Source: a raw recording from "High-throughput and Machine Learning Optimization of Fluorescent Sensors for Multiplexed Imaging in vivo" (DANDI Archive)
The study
The project optimizes genetically encoded calcium indicators and asks how well they report neuronal activity in vivo. Neurons in the primary visual cortex of living mice expressed one green (eGCaMP2+ or jGCaMP7s) or red (jRGECO1a or jRCaMP1b) sensor and were filmed by two-photon microscopy, several fields and depths per mouse.

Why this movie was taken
It is one recording of many, not chosen for what it shows, and may be uneventful. Mouse C3 (about 90 days old; the file identifier says control group), imaging site 1, field 3, expresses jRCaMP1b, a red sensor that brightens as calcium rises with firing; excitation 1100 nm. Drifting gratings were shown, but their times and directions are not in the file. Left: fluorescence in gray. Right: dF/F of the same field against each pixel's 25th percentile, from -2.7% (black) to +10.7% (white), smoothed in space and by a 3-frame running mean; fine flickering grain is noise. The clip covers 0 to 59.6 s in 150 frames, each averaging 12 raw frames (about 0.4 s), so faster changes are blurred. It is an excerpt (raw frames 7300-9099 of 9640). Motion and bleaching are not corrected; scale is not recorded.

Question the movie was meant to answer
Does jRCaMP1b fluorescence change during visual stimulation, and if so where, when and by how much?

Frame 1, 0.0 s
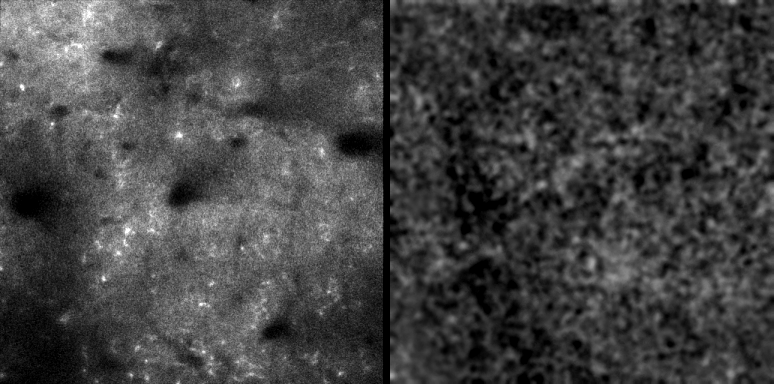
Axons, dendrites and synapses in one thin optical section of mouse primary visual cortex fill this field, a felt of neuropil diffusely lit by jRCaMP1b. Few cell bodies stand out, so the signal probably comes mostly from many fine processes pooled together. Blood vessels carry no sensor and leave dark gaps, with shaded tissue around them. The small bright spots could be brightly labelled processes, sensor aggregates or autofluorescent granules; one frame cannot separate these.

When a neuron fires, voltage-gated channels admit calcium, which binds the sensor's calmodulin domain and makes its red fluorophore brighter. In other work, V1 neurons respond selectively to the orientation and direction of drifting gratings, and jRCaMP1b signals fall by half about 0.5 s after a grating ends (PMC4846379), so signals lasting several seconds imply prolonged firing, while single spikes are poorly resolved. The recording asks whether grating-driven activity lifts this signal, and whether it does so in individual cells or across the neuropil.

At this moment the tissue sits near its resting calcium level: dF/F is low and grainy nearly everywhere. A faint, diffuse patch of neuropil below and to the right of the central vessel is about 2-3% above its surroundings. That may be weak local activity, but noise could also produce it.

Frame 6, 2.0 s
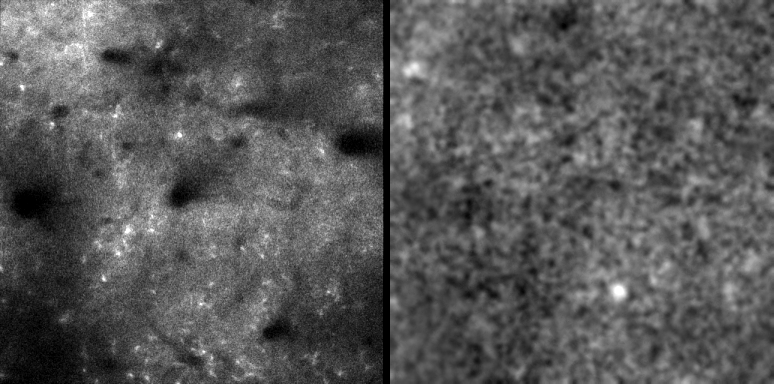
Calcium rises sharply in one compact structure below and to the right of the central vessel, most likely a soma or large dendrite whose neuron fires a burst. Its jRCaMP1b signal emerges faintly at 0.4 s, is clear by 0.8 s and reaches the top of the dF/F scale at 1.2-1.6 s; in the unclipped fluorescence it is about 15-19% above baseline from 0.8 to 2.0 s. The absence of decay by 2.0 s suggests that firing continues. A second focus, near the upper-left edge, follows at 1.2 s, reaches about 15% at 1.6 s and then weakens, and a fainter one appears just left of the right-edge vessel at 1.2-2.0 s. The first two match no obvious bright body in the raw fluorescence, so dimly labelled somata or large dendrites are both possible.

The surrounding neuropil also rises, by about 3% until 1.6 s, then eases by about 1%, probably reflecting pooled activity of many processes. The fine texture of the tissue neither shifts nor loses match with its average appearance, which argues against sideways or depth movement. Whether a grating drove this is unknown.

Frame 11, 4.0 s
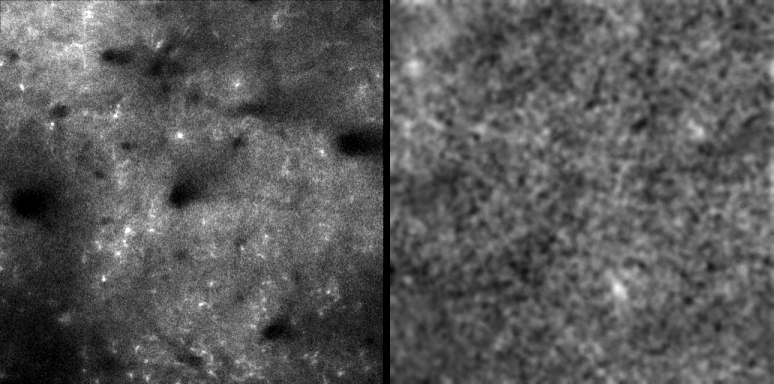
Calcium eases but stays high in the active structure below and to the right of the central vessel. Its unclipped jRCaMP1b signal slips from about 17% above baseline before 2.0 s to roughly 10-14% from 2.4 to 4.0 s, so firing has probably slowed rather than stopped: jRCaMP1b falls by half about 0.5 s after a visual drive ends (PMC4846379), and a brief burst would have decayed by now. The apparent shrinkage of the spot from 2.0 to 2.8 s partly reflects the surrounding neuropil dimming beneath a signal at the top of the display.

The upper-left focus weakens to about 5% by 2.4-2.8 s, then recovers to 7-8% by 3.6 s. A faint focus just left of the right-edge vessel follows the same course, dipping at 2.4-2.8 s and brightening again from 3.2 to 4.0 s. The neuropil dips to about 1.4% at 2.8 s and returns to 2.3% at 3.6 s. Such a shared dip and recovery suggests a second wave of common input to these processes. The tissue texture stays in place, so movement is an unlikely cause.

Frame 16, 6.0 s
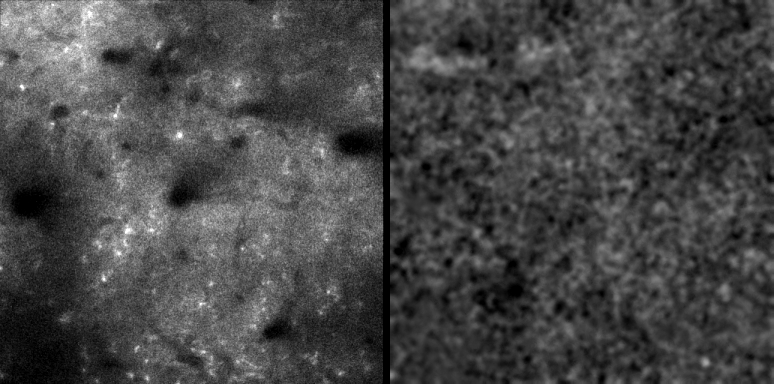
Calcium returns to rest in the three active structures, which suggests their firing has stopped and clearance has caught up. The one below and to the right of the central vessel stays bright through 4.4 s, then drops from 4.8 s, is faint at 5.2 s and is lost in the noise by 5.6 s. Its signal has lasted about five seconds, so one brief burst followed by slow sensor decay is less likely than repeated or prolonged firing. The focus near the right-edge vessel and the upper-left one fade over the same second, as if a shared drive had ended.

The neuropil also darkens broadly, from about 2% at 4.4 s to 0.5% at 6.0 s, most deeply below the central vessel. Less pooled activity is the simplest cause. Blood absorption could contribute, but the vessels in view show no matching change in width, and the tissue texture gives no sign of a depth shift. A faint horizontal band near the upper-left edge at 5.2-6.0 s has no clear cause; it could be a brief rise in a long process or noise. A tiny bright punctum near the lower-right corner begins to brighten at about 5 s.

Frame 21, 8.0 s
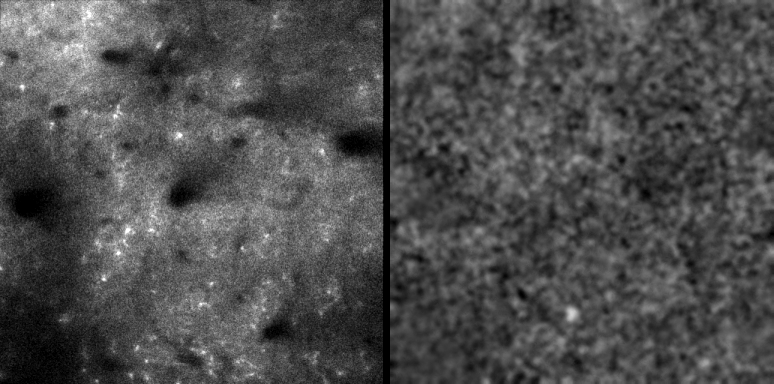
Calcium probably rises briefly in one compact structure left of the lower vessel, while the neuropil recovers from its dip and starts to fall again. The new jRCaMP1b focus is absent at 6.4 s, bright by 7.2 s, strongest at 7.2-7.6 s (about 15% in the unclipped fluorescence) and dimmer at 8.0 s. It is about as wide as the earlier active structure below and to the right of the central vessel, so a soma or a large dendrite is possible, but its signal lasts only a second or so, which fits a short burst. A much smaller bright punctum near the lower-right corner, rising since about 5 s, peaks at about 14% at 7.2 s and is fading by 8.0 s; its size suits a bouton or spine.

The neuropil brightens broadly, to about 1.8% at 7.2 s, which rules out bleaching as the sole cause of the earlier dip. Pooled activity is the likeliest cause; blood volume could add to it, but the stable tissue texture argues against a depth change. The upper-left band is fading by 6.4 s. The previously active structures stay quiet.

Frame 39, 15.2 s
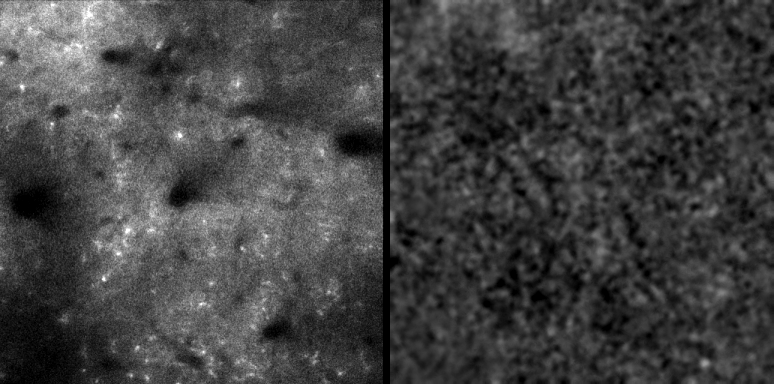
Calcium rises in several small structures between the left-edge and central vessels while the neuropil goes through a larger, double-peaked swing, then falls quiet. At 9.2 s the surrounding jRCaMP1b signal is up by about 3%, and two compact foci and a fainter one stand out above it. The strongest focus dims at 10.8 s, brightens again at 11.6-12.4 s and is lost by 14.0 s; about four seconds of signal means sustained or repeated firing in a dendrite or small cell rather than one spike. A separate focus beside the dark branching structure above the central vessel follows the same course from about 9.6 to 13.6 s. Tissue texture around both stays in place, so displaced bright puncta cannot explain them.

The neuropil eases to 1.4% by 10.8 s, rises again to 2.3% at 12.0 s, and is broadly dark by 14.0 s and still low at 15.2 s. The shared two peaks and common end suggest one drive, perhaps visual, reaching many processes; blood volume could add to the field-wide part. The focus left of the lower vessel is gone by 9.2 s, supporting a brief event.

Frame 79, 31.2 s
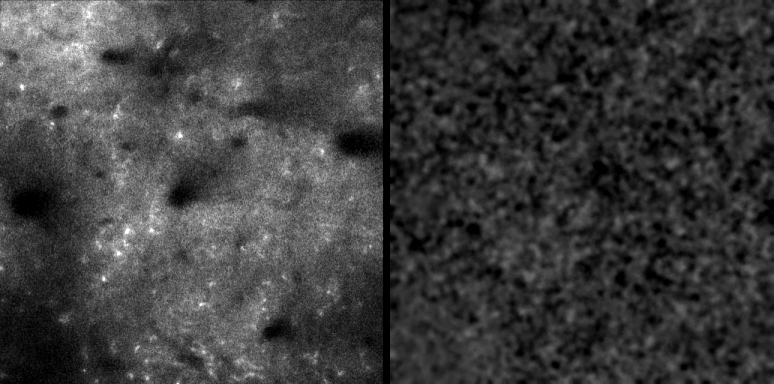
Calcium rises across much of the neuropil twice in this interval, each time with different compact structures active, probably because two separate drives recruit different neurons. The first pooled jRCaMP1b rise starts near 16.4 s, reaches about 3.4% at 17.6-18.0 s and is over by 21.2 s. With it, a compact structure near the top edge reaches the top of the scale at 17.2-19.6 s for the first time, and the one between the left-edge and central vessels, active earlier at 9-13 s, fires again from 17.2 s to about 20 s. A focus just below it peaks later, at 20.0-20.4 s.

The second rise starts at 23.6-24.0 s, reaches about 4% at 25.2 s, eases by 26.4 s with a small rebound at 27.2 s, and falls low by 29.2-31.2 s. Now those structures stay silent, and one at the central vessel's upper-left margin reaches the top of the scale at 25.2 s and persists to about 29 s, outlasting the main peak. A diffuse patch left of and above the right-edge vessel is active near 26.4-27.2 s.

The left-edge vessel brightens less than the tissue, arguing against simple added background light. Tissue texture stays in place and keeps its detail, so movement or a depth change is unlikely; blood absorption could still contribute to the field-wide swing.

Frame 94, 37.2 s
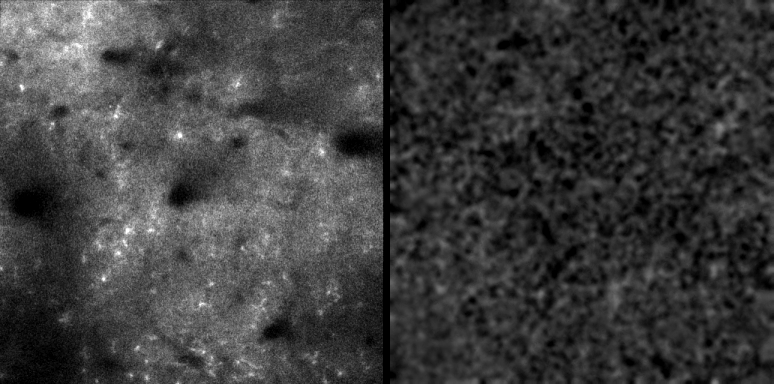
Calcium rises again across the neuropil, and two structures that were active together at the start of the movie respond together again, which suggests that their neurons prefer the same input. The pooled jRCaMP1b signal is still low at 32.0 s, up by about 3.7% at 33.6 s, eases through 36.0 s and is low again at 37.2 s. Both side vessels again brighten less than the surrounding tissue. Similar rises came near 17.5 and 25.2 s, so the spacing is about 8 s, as repeated gratings would give, but without stimulus times that remains a guess.

The structure near the upper-left edge, first active at 1.2-4.4 s, goes well past the top of the scale, to about 20-24% in the unclipped fluorescence at 33.2-34.4 s, then nearly fades by 35.6 s. The one below and to the right of the central vessel, first active at 0.4-5 s, emerges at 32.8-33.2 s, has a second peak at 35.6 s as the neuropil declines, and is barely visible at 37.2 s. The structure between the left-edge and central vessels stays silent. These separate time courses, with no measurable local movement, favour local firing over a field-wide depth or blood-volume change.

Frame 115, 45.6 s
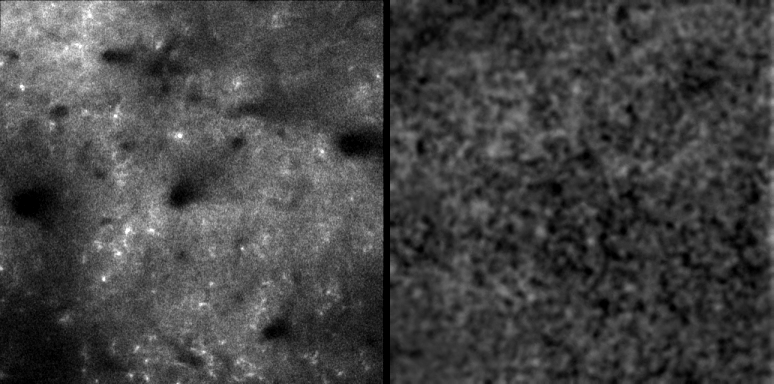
Calcium rises together across the neuropil again and this time holds a plateau, probably because many axons and dendrites are driven for about four seconds. The pooled jRCaMP1b signal is low until 39.6 s, up by about 3% at 41.2-44.0 s and mostly down by 45.6 s. With similar rises near 1.6, 9.2, 17.6, 25.2 and 33.6 s, the spacing is close to 8.0 s. This matches the trial length in earlier work with this sensor, 4 s of gray then 4 s of grating (PMC4846379), and strengthens the case for repeated gratings; spontaneous vessel oscillation has a similar period near 0.1 Hz (PMC11023696), but the vessels in view do not change width in step.

Between the left-edge and central vessels, a compact structure stays at the top of the scale from 41.2 to 44.8 s (about 15-22% unclipped) and is nearly gone by 45.6 s, probably a dendrite or small cell firing for several seconds. The focus beside the dark branching structure above the central vessel returns at 41.2-42.8 s, so both structures seen at 9-13 s are active together again. A focus left of the lower vessel, at a different spot from the one active at 7-8 s, stands out at 43.2-44.8 s. A tiny bright punctum near the lower edge reaches the top of the scale and fades sooner; it does not move, so it is probably a spine or bouton filling with calcium.

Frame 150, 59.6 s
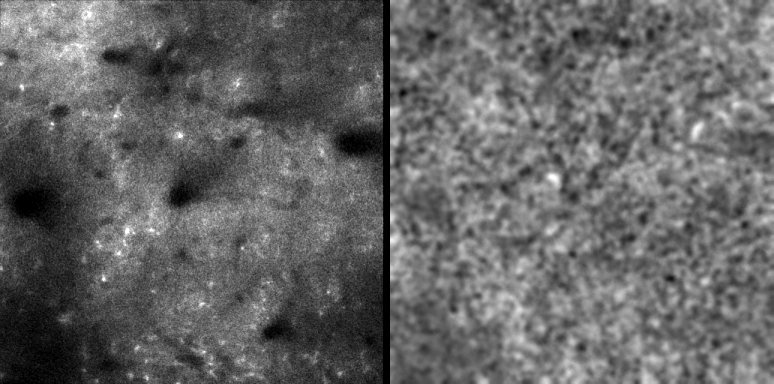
Calcium rises across the neuropil twice more, and each rise recruits compact structures seen active together before. The first pooled jRCaMP1b rise starts at 48.4 s, after a faint lead in patches below-left of the central vessel and near the right-edge vessel, peaks at about 3.9% at 50.0 s, is still 2.7% at 51.6 s and reaches its low by 54.4 s. From 49.2 to about 53 s, the structure between the left-edge and central vessels and the one near the top edge are both at the top of the scale, as they were at 17-20 s, so the same neurons or dendrites probably share a preferred input.

The second rise starts near 55.6-56.4 s and stays at 3.4-3.9% from 57.2 to 59.6 s. It shows first in a patch left of and below the right-edge vessel, favouring local activity, and the left-edge vessel again brightens less. The focus at the central vessel's upper-left margin, active at 24-29 s, returns from 56.8 s; its surroundings do not shift, so the same cell or dendrite probably fires again. The structure below and to the right of the central vessel responds weakly. A crescent beside the right-edge vessel at 58.4-59.6 s lies where a focus was active at 1-5 s, so it too is more likely local calcium than movement. The roughly 8 s spacing holds through both rises.

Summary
Calcium in this patch of mouse V1 rose and fell in two overlapping patterns. When neurons fire, calcium enters and binds jRCaMP1b. The sensor then brightens, and it fades over a second or two as pumps and exchangers clear the calcium. Across the neuropil, pooled fluorescence rose by about 3-5% every 8.0 s, reaching half its height near 0.7, 8.8, 16.5, 24.3, 32.6, 40.3, 48.8 and 56.5 s. The last rise was still in progress when the clip ended.

Against this background, compact structures, probably dendrites or small or dimly labelled somata, responded strongly on only some cycles. The kymograph follows one between the left-edge and central vessels. It was active at about 9-13, 17-20, 41-45 and 49-53 s, and silent in the rises near 1, 25, 33 and 57 s. Another, below and to the right of the central vessel, was active from 0.4 to 5 s and at 33-36 s, and weakly after 57 s. The tissue moved too little for movement to explain these signals.

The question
Yes, jRCaMP1b fluorescence changed: by about 3-5% across the neuropil on every cycle, and by roughly 12-21% (peaks averaged over about 1 s; the dF/F display clips at 10.7%) in the main compact structures, usually for 2-5 s. The clearest evidence is at 0.8-4.4, 9.2-12.8, 17.2-20.4, 25.2-28.0, 33.2-36.0, 41.2-44.8 and 49.6-53.2 s. Grating drive is very likely, though the file holds no stimulus times. Earlier work with this sensor used 40 trials of 4 s gray then 4 s grating, 320 s in all (PMC4846379), which fits the length of this recording. If trials start with the recording, gratings fall at 0.7-4.7 s and every 8 s after, within about 0.4 s of each rise. In three other fields of this mouse and one of two jRGECO1a fields in another, every predicted grating outshone the gray before it; the other jRGECO1a field was unclear. A free-running vessel rhythm would not keep step with the start of separate recordings. Blood absorption may still add to the field-wide swings, and single spikes cannot be resolved.

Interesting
1. Several structures responded again four cycles (about 32 s) later. The kymograph structure was active in cycles 2, 3, 6 and 7, the one near the dark branching structure in 2 and 6, the upper-left and below-right ones mainly in 1 and 5, the top-edge one in 3 and 7, and the one at the central vessel's margin mainly in 4 and 8. Eight directions in 45° steps, shown in a fixed order, would make this orientation tuning, with opposite directions four steps apart. Of all 105 ways to pair the eight cycles, this pairing gave the most similar activity patterns, here and in two other fields of the same mouse with eight full cycles. Here the match came from the compact structures and was lost without them, and a field with seven cycles did not show it. Confidence is fairly high. Test: align traces to the stimulus log and repeat with shuffled directions.

2. Some activity fell outside the predicted gratings. The focus left of the lower vessel fired once, at 7-8 s, with a small neuropil rise, and a punctum near the lower-right corner was bright then. Spontaneous firing would explain this. Confidence is moderate. Test: record the same field during gray screen only.

3. The last three neuropil rises were sustained (above 2% for 3-4 s), while the first five were brief (1.6-2.4 s). Cycles with the supposed same orientation differed, so orientation alone does not explain this; direction preference, arousal or anaesthetic depth might. Confidence is low. Test: record pupil or brain state and compare repeats of each direction.

